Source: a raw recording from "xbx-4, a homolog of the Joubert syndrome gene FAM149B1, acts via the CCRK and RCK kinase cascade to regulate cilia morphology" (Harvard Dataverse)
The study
The authors film XBX-4, the worm homolog of the Joubert syndrome protein FAM149B1, in sensory cilia of live wild-type worms and dyf-18 mutants (DYF-18 is the worm CCRK kinase), in AWA, amphid and phasmid neurons, for kymographs and particle velocities.

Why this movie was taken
It is one of several wild-type phasmid (tail) recordings. The deposit holds every recording, including ones filed as not moving or discarded, so particle movement should not be assumed. Grey is GFP::XBX-4 from the xbx-4 promoter (promoter and tag order inferred from the file name). One panel, one channel (488 nm), single plane: 512 x 512 px, 0.133 µm per pixel, 290 frames 0.301 s apart, 0 to 86.9 s. No stimulus is recorded; age, immobilisation and orientation are unknown. Dendrites and autofluorescence may also appear; nothing in the frames is labelled. Contrast is fixed with gamma 0.5, the brightest spots may clip, and bleaching is uncorrected. The stack was probably motion-aligned, so shifting black edges and whole-image jumps or rotations can be artefacts; out-of-plane signal is not captured.

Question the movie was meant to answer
Where is GFP::XBX-4 in wild-type phasmid cilia, and do any particles move along them, in which direction and how fast?

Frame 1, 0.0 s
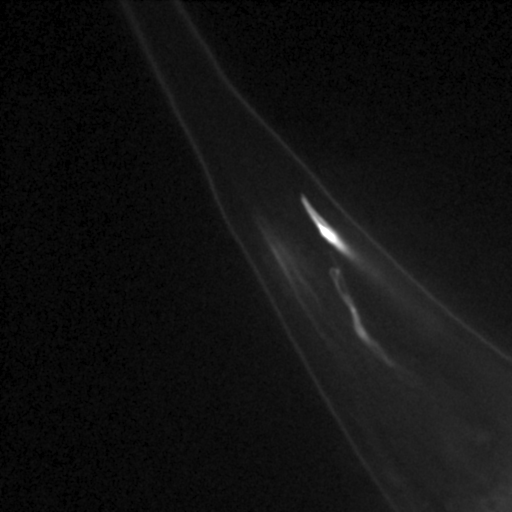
The phasmids are paired chemosensory organs in the worm's tail. On each side, PHA and PHB send dendrites backward from the lumbar ganglion, each ending in a cilium that runs through a glial channel toward the outside. In these cilia, kinesin-2 motors are known to carry IFT trains from the base along doublet microtubules, OSM-3 continues along the distal singlets, and dynein-2 returns them. CCRK-family kinases such as DYF-18 help regulate cilium length and IFT. The movie asks whether XBX-4 travels with such trains, shuttles differently or stays put.

At the start, GFP::XBX-4 is concentrated in one ciliary bundle pointing toward the narrowing tail tip. Roughly 4 µm of slender shaft extends from a much brighter swelling and resolves near it into two strands about half a micrometre apart, probably the PHA and PHB cilia. That swelling could be a protein pool at the ciliary base or proximal cilium, or overlapping cilia; its core is clipped over about 3 µm, hiding particles there. Phasmid cilia are about 8 µm long in other work (PMC11043347), so part of this swelling may be proximal cilium rather than base, or the visible shaft may end where it leaves focus. Fainter signal fading headward is probably dendrite leaving focus. The dim streaks across the tail are probably the opposite phasmid, and the kinked, looped strand near the midline may be autofluorescent rectal lining. No discrete train stands out, and one frame cannot reveal movement.

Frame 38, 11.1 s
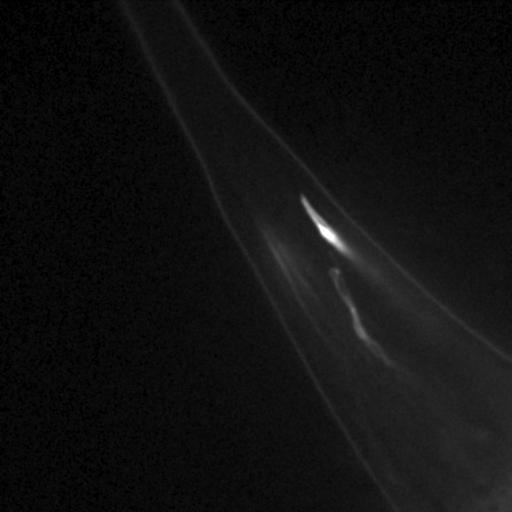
The phasmid cilia keep essentially the same XBX-4 distribution over these 11 s: most remains in the swelling, with less along the shaft, whose length and two-strand pattern hold. The saturated core retreats by about 0.4 µm at its headward edge and the signal there dims by roughly 15%. Since the kinked strand and the shaft fade a little too, bleaching or a small focus change explains this better than XBX-4 leaving the pool.

A steady profile does not mean static molecules. In other worm cilia, anterograde IFT runs at roughly 0.75 µm/s in the middle segment and about 1.2 µm/s distally, with return at 1.1 to 1.35 µm/s (PMC3112216), so a train could cross this shaft in well under 11 s. Frames 0.3 s apart show no recurring bright or dark track crossing either strand at those speeds. Trains adding about a fifth of the local brightness every few seconds should have shown, but weaker or rarer ones could be missed. Balanced entry and return, diffusion or stable anchoring could all give this picture, and neither direction nor speed can be assigned.

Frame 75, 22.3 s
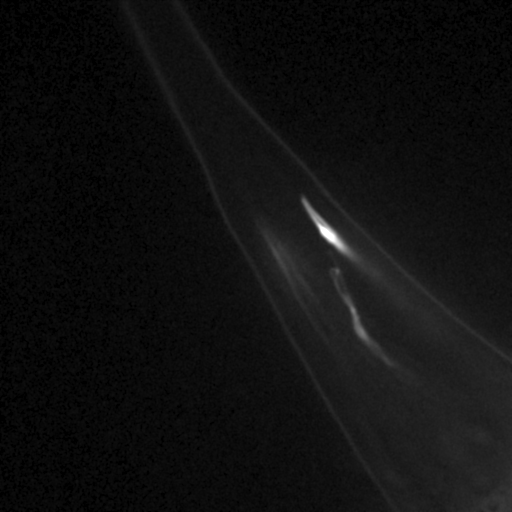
The phasmid cilia end this interval with XBX-4 in the same proximal-heavy arrangement, but a movement of the tail interrupts it. From about 14 to 17 s the headward half of the swelling brightens by some 60%, the distal shaft dims by about 40%, and the kinked strand shifts by about 0.2 µm relative to the cilia and sharpens. All of this starts within about a second and largely reverses within another. Cilia on both sides of the tail and the unrelated strand change together, so a twitch or tilt through focus is the cause, not XBX-4 rushing back to the base. The reset is incomplete: at 22.3 s the distal shaft is still about a quarter dimmer than before, which is a new focal position and not lost protein.

The twitch separates the two shaft strands. Near the swelling, the fainter strand brightens by about 30% together with the headward part of the swelling, while the brighter strand dims. Two cilia lying at slightly different depths explain this best, consistent with PHA and PHB sharing one glial channel with staggered bases. After the tail settles, no bright spot travels along either strand, so most visible XBX-4 is either retained or exchanging evenly; direction and speed remain unassigned.

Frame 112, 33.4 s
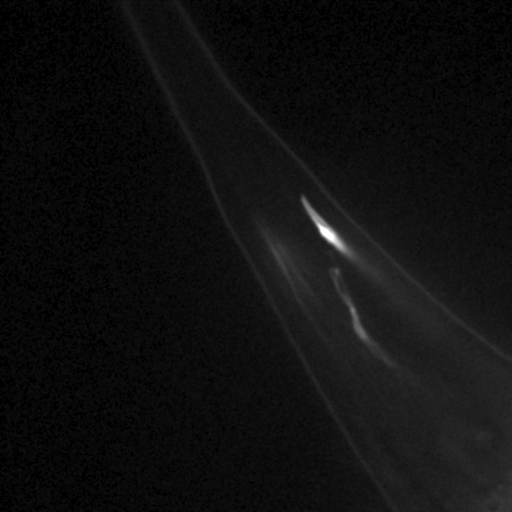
The phasmid cilia keep XBX-4 concentrated in the proximal swelling, with a weaker, smooth signal along the shaft and no build-up at the visible distal end. If that end is the true tip, the missing pool is informative: a protein carried outward by IFT but poorly returned would be expected to accumulate there, as IFT particles do in worm dynein-2 mutants (PMC3112216). If XBX-4 is entering this shaft, return by dynein-2 or diffusion is probably keeping pace; a mostly anchored protein would look the same.

The cilia do not measurably lengthen, because the visible tip and the tailward edge of the swelling both hold their places within about 0.1 µm. The bright core loses almost half a micrometre at its headward edge and dims there by about a tenth, while the shaft gains nothing to match. The opposite phasmid and the kinked strand fade by similar amounts, so bleaching or a slow drift through focus is likelier than release of XBX-4. No particle can be followed in either strand, so direction and speed stay unassigned.

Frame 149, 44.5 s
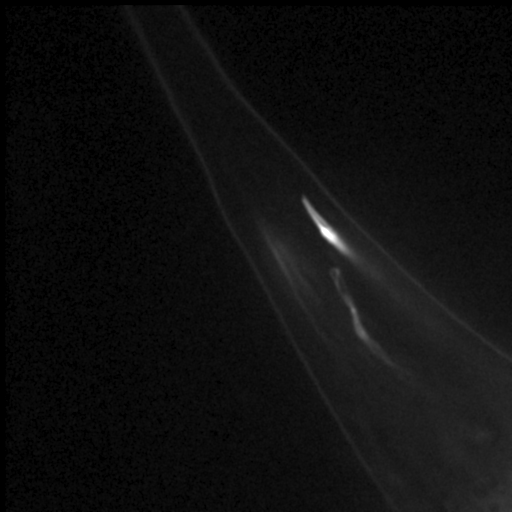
The phasmid cilia retain most of their XBX-4 in the proximal swelling through the middle of the recording, with a weaker continuous signal along both strands and still none gathering at the visible tip. The clipped core now spans about 1.9 µm, although saturation and blur widen it. Many Joubert-linked proteins sit in the transition zone, which in phasmid cilia lies about 0.3 to 1 µm from the ciliary base (PMC11043347). XBX-4 here reaches beyond such a band, so it may also be held in the neighbouring periciliary or proximal-segment region, or the transition zones of two staggered cilia may overlap in the image.

The core shortens by about 0.4 µm and the headward half of the swelling dims by nearly a fifth, while the shaft stays almost constant and no bright spot moves into it. Bleaching alone should dim the shaft too, so the headward part is probably also sinking out of focus. Neither change requires XBX-4 to leave the pool. Particle direction and speed remain unassigned.

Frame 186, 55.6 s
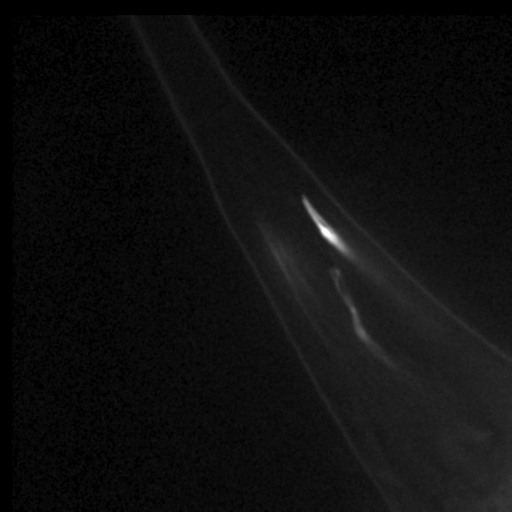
The phasmid cilia still keep XBX-4 mainly in the proximal swelling, but its headward half has dimmed enough to show uneven packing: a dense tailward core clipped over about 1.5 µm and a weaker headward shoulder. XBX-4 may be denser in one ciliary compartment than in its neighbour, or the PHA and PHB bases may be staggered; without a transition-zone marker these cannot be firmly separated, although the independent brightening of the two strands during the earlier twitch favours two cilia.

The shaft as a whole stays within a few percent and the tip gains no pool. One faint candidate for movement appears from about 51 s: a patch roughly a micrometre long, no more than about 5% brighter than its surroundings, drifts from near the tip toward the swelling at 0.2 to 0.3 µm/s. That is several times slower than worm retrograde IFT, at 1.1 to 1.35 µm/s (PMC3112216), and the surrounding tail tissue shifts and changes brightness at the same time. Slow tilt of the cilium could produce it, so it is not secure evidence of transport, and no compact particle can be followed in either direction.

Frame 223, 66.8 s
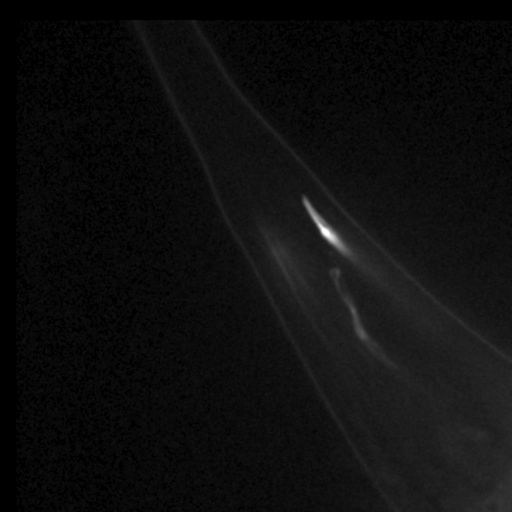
The phasmid cilia still hold XBX-4 mostly proximally, and the densest part is now a compact tailward core clipped over about 1.1 µm, with a dimmer headward shoulder. The core runs straight into one shaft strand, while the fainter strand passes beside it toward the shoulder. This favours staggered PHA and PHB bases, each with its own XBX-4 concentration, though one cilium with dense and sparse zones remains possible.

The faint patch drifting toward the swelling is lost by about 57 s and does not recur, which gives no support for regular return traffic. The bright region's headward edge retreats by about 0.3 µm and the shoulder dims by roughly a fifth, but the shaft hardly changes and the tip still forms no pool, so XBX-4 is probably not being exported into the shaft. The shoulder fades much more than the kinked strand or the opposite phasmid, so bleaching is not the whole cause; that cilium is probably also moving out of focus. Shaft length is unchanged and no spot can be followed along either strand. Retention or balanced exchange still fits; direction and speed remain unassigned.

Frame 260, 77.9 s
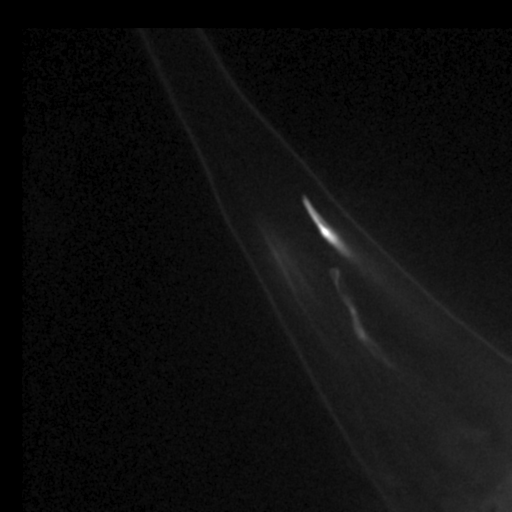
The phasmid cilia hold XBX-4 in the same arrangement, with a dense proximal core, a weaker headward shoulder and a continuous shaft signal that ends without a visible tip pool. The core and shoulder dim by about 15% and the signal fading headward shortens by about 0.2 µm, whereas the distal shaft holds and the kinked strand and the streaks across the tail fade by only a few percent. Bleaching shared by the whole tail cannot explain such unequal loss. A continuing slow tilt of the headward part out of focus fits better, although some redistribution of XBX-4 cannot be excluded. The core still lines up with one strand and the shoulder with the other, so staggered PHA and PHB bases remain plausible.

Along the shaft, XBX-4 declines gradually without an obvious step. Worm channel cilia change from doublet to singlet microtubules partway along, so these frames give no sign that XBX-4 stops sharply at that transition, although overlap of the two cilia could hide one. Shaft length is steady and no particle can be followed, leaving retention or balanced exchange possible and direction and speed unassigned.

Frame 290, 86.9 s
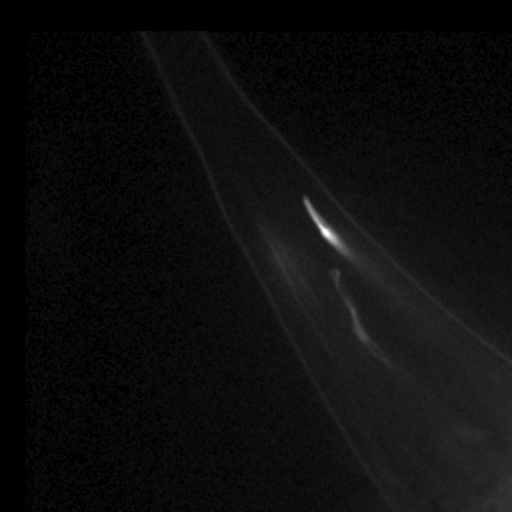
The phasmid cilia finish the recording with XBX-4 still packed proximally, a weaker continuous signal along both strands and no visible tip pool. Tip and core shift together by only about 0.1 µm, so the cilia neither lengthen nor shorten measurably. The core, shoulder and headward signal have almost stopped dimming, with no return of brightness toward the dendrite.

Over 87 s, the proximal concentration persists through one brief twitch and a long, uneven loss of brightness in which the headward shoulder falls to less than half while the brighter shaft strand loses far less. XBX-4 is probably retained proximally, or replaced as fast as it leaves, while the shaft holds a smaller population that could be bound, diffusing or riding dim IFT trains. Frames 0.3 s apart show no recurrent tracks at IFT speeds in either strand. After the twitch, trains about a tenth as bright as the main strand, or a fifth as bright as the fainter one, passing every few seconds should have been visible there. Sparser or dimmer trains, and anything inside the clipped core, are not excluded. Photobleaching recovery would separate retention from exchange.

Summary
Phasmid cilia sense chemicals at the tail and are known to be built and maintained by IFT, with kinesin-2 carrying material outward and dynein-2 returning it. In this movie, GFP::XBX-4 stays concentrated in a swelling at or near the ciliary base, with a weaker continuous population along roughly 4 µm of shaft and no visible tip pool. Two strands about half a micrometre apart, probably PHA and PHB, leave the swelling. The main event is a tail twitch from about 14 to 17 s: the headward swelling and the fainter strand brighten while the brighter strand and distal shaft dim, and the unrelated kinked strand shifts and sharpens. It largely reverses, so it is movement through focus. Afterwards the swelling fades steadily, leaving a dense tailward core and a weaker headward shoulder by 55.6 s. The clipped core falls from about 3 µm long at 0 s to about 1.1 µm at 66.8 s and 0.8 µm at 86.9 s. The kinked strand and the opposite phasmid lose about a third, compatible with bleaching, but the shoulder loses more than 60% and the distal shaft only about a fifth, so slow tilt probably adds to it. The shaft gains no matching pool. XBX-4 is therefore probably retained proximally or exchanged evenly, and the cilia show no measurable change in length.

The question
The movie answers the question partly. Location is reasonably clear: frames from 0 to 86.9 s show XBX-4 densest proximally and weaker along the shaft. The frames at 66.8 and 86.9 s show the dense core best because less of it is clipped. Without a marker, the core cannot be assigned to transition zone, periciliary region or middle segment. Phasmid cilia are about 8 µm long in other work (PMC11043347), so the swelling may include proximal cilium, or the visible tip may be where the cilium leaves focus; the absence of a tip pool is therefore provisional. For movement, traces through successive frames 0.3 s apart, outside the twitch, show no recurrent particles at IFT speeds, 0.75 to 1.35 µm/s (PMC3112216), in either strand. After the twitch, regular trains adding a tenth of the main strand's brightness, or a fifth of the fainter one's, should have been seen. One patch no more than about 5% above its surroundings drifts toward the base at 0.2 to 0.3 µm/s between about 51 and 57 s, but the tail shifts at the same time, so I do not count it as transport. I give no direction or speed. Dimmer or rarer trains could still be present, and clipping hides the core.

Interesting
1. The base and shaft dim unequally after the twitch: the shoulder falls to about a third of its brightness just after the tail settled, while the distal shaft holds or rises slightly. The twitch itself shows that tilt alone can move base and shaft brightness in opposite directions, so slow tilt is the likelier cause and transfer of XBX-4 the weaker one. Confidence is moderate. Unclipped z-stacks and photobleaching of base or shaft separately would test it.

2. The fainter strand and the shoulder brighten together during the twitch and later fade together, while the other strand behaves differently. PHA and PHB therefore probably lie at different depths with staggered bases, each with its own XBX-4 concentration. Confidence is moderate. Cell-specific labels with a transition-zone marker such as MKS-5 would distinguish this from two zones within one cilium.

3. Shaft XBX-4 tapers without a clear step or visible tip pool. It may enter the distal singlet region and return efficiently, or bind along the axoneme. Confidence is moderate for the taper and low for the mechanism, since the true tip may be out of focus. Co-imaging an IFT protein and a microtubule marker, then comparing OSM-3 and dynein-2 mutants, would test dependence on transport.

